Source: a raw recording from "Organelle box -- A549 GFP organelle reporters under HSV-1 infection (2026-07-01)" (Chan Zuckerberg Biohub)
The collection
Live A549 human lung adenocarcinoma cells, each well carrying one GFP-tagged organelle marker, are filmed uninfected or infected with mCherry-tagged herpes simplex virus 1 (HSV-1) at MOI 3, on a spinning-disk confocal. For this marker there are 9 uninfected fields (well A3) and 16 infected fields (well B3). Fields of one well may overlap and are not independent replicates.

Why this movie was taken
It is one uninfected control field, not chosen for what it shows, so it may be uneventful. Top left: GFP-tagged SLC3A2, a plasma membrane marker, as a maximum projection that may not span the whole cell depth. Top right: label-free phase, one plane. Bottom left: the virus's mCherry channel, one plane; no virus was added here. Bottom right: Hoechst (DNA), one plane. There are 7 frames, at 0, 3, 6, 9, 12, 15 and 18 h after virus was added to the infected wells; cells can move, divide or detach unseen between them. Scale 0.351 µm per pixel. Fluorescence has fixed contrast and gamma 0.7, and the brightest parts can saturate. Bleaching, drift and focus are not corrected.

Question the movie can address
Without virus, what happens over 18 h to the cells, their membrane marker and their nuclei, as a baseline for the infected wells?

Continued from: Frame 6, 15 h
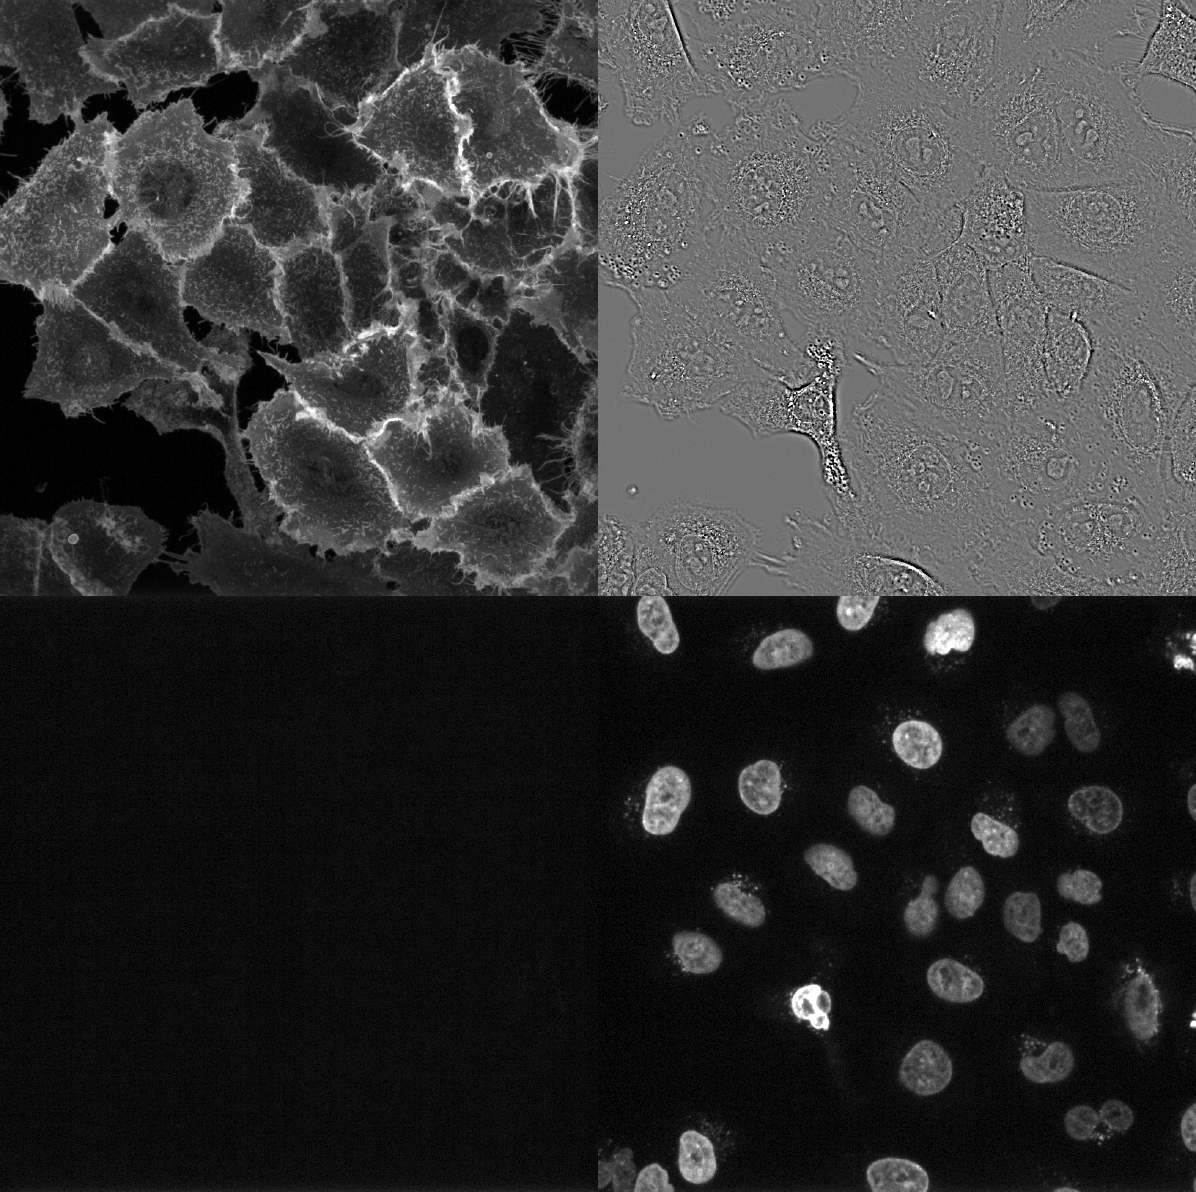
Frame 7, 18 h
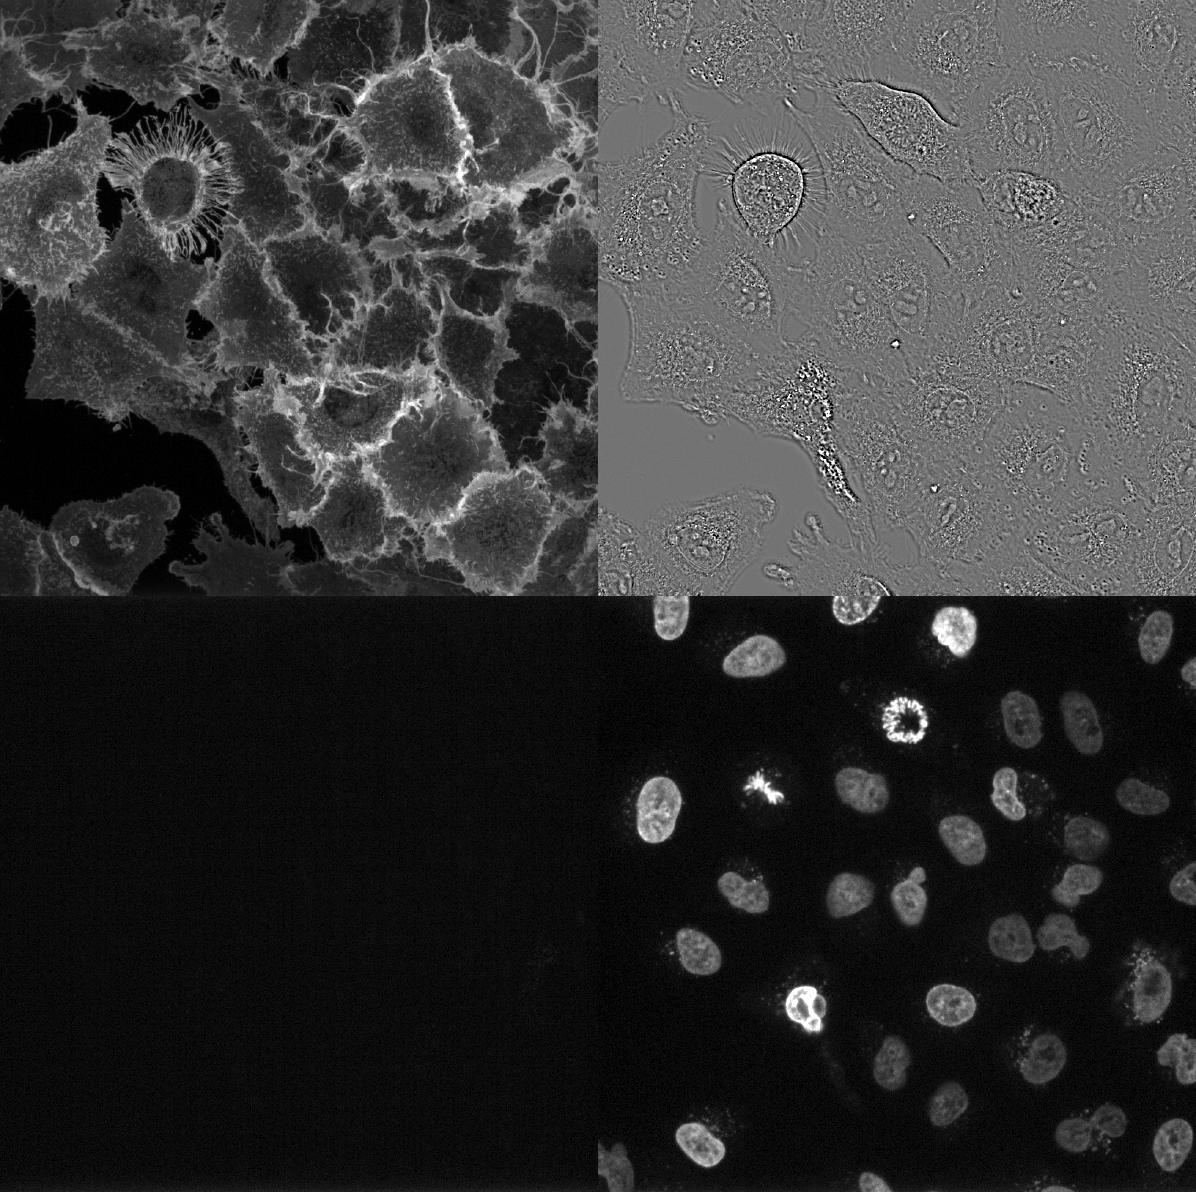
The uninfected cells are still dividing at 18 h, and two are caught in mitosis. The cell beside the left-hand gap, flat at 15 h, has rounded up, with condensed chromosomes in a ragged band, probably late prometaphase or a metaphase plate seen edge-on. Its radial, SLC3A2-lined retraction fibres mark its former footprint; in other cells such fibres carry small integrin adhesions that hold the dividing cell down [PMC9106588]. The dim SLC3A2 cell in the upper gap has drawn in but stays elongated. Its chromosomes form a ring around a clear centre, probably a prometaphase rosette viewed along the spindle axis.

Below, a broad SLC3A2-rich cell with one large nucleus has been replaced by two smaller ones, each nucleus holding somewhat under half its Hoechst signal in this plane, so probably daughters of an unseen division. At the upper right edge, two ordinary nuclei and spread membrane now lie where the drawn-in cell and bright Hoechst masses were, as expected after mitosis. Lower on the same edge the retracted cell has also re-spread, with a lobed interphase nucleus.

The cell with the dense, pale-lobed nucleus has lost its sharp, tall edges but keeps its granule-packed process and condensed chromatin, weakening delayed death. mCherry stays dark: rounding and condensed chromatin belong to the uninfected baseline.

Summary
Uninfected A549 cells crawled, flattened and divided until loose islands became a nearly continuous layer, covering about 67% of the field at 0 h and 91% at 18 h. SLC3A2, which in other work carries amino acid transporters and associates with β1 integrin [PMC3125211], stayed at edges, contacts and fibres even as cell shape changed. One cell also gathered some of it beside the nucleus from 12 h.

A bright, rounded interphase cell flattened by 3 h and spread further by 6 h. A spiky cell in probable prophase at 6 h had become two flat daughters by 9 h. Another cell, flat at 6 h, was a rounded, late-mitotic pair at 9 h, and both daughters had spread by 12 h. At 15 h two drawn-in cells cut by the edge of the view were probably in mitosis, and both places held spread cells by 18 h. At 18 h two more cells were in mitosis, one with a ragged chromosome band and one with a ring. Other divisions are inferred from nuclei replaced by smaller pairs. Each new nucleus held roughly a third to a half of the old one's in-plane Hoechst, much as in the division caught at 9 h, which makes migration the weaker explanation.

By rough count, nuclei in view rose from about 26 to 37, through division and probably some migration into view. One cell kept a dense, pale-lobed nucleus throughout without dividing. I saw no clear death.

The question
The movie answers partly. Without virus, cells keep spreading and dividing, fill most open substrate (0 against 18 h), and return to flat interphase after mitosis (6, 9 and 12 h). SLC3A2 remains at the surface, and its projected signal per covered area stayed nearly level, ending about 5% above its start. That brightness also follows folding and apposed membranes, so these frames cannot measure its amount. Most nuclei stay interphase, with changeable lobes. Rounding, retraction fibres, rim-gathered chromatin (once, in prophase) and condensed chromosomes all occur here without virus, so none alone marks infection. mCherry stays dark throughout, whereas one infected field of the set brightens from 6 to 9 h. One field sampled every 3 h cannot give reliable division or death rates, and most mitoses were missed.

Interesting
1. One daughter of a probable division between 3 and 6 h, near the lower right, has a lobed nucleus at 6 h that appears as two small, touching nuclei from 9 to 18 h, with no evident SLC3A2 border between them. Together the two hold about as much in-plane Hoechst as the sister's single nucleus, so a dumbbell or split nucleus fits better than failed cytokinesis. Moderately sure. Test with Hoechst and lamin z-stacks and faster filming.

2. The dense nucleus stays condensed for 18 h while its cell extends a process, contracts and relaxes. Its round, pale compartment holds weak Hoechst signal, so it is probably a decondensed lobe or micronucleus, not a vacuole. This could be stable stress, arrest or senescence; slow death is less likely. Sure of persistence, unsure of cause. Test with γH2AX, p21, caspase-3, lamin and lysosome markers, plus longer filming.

3. The two mitotic cells at 18 h differ: one is round and ringed by SLC3A2-lined fibres, while the SLC3A2-dim one stays elongated. Stage, crowding or adhesion could explain this; a role for SLC3A2 level is only a guess. Test with minute-scale filming of many mitoses, SLC3A2 knockdown and controlled density.

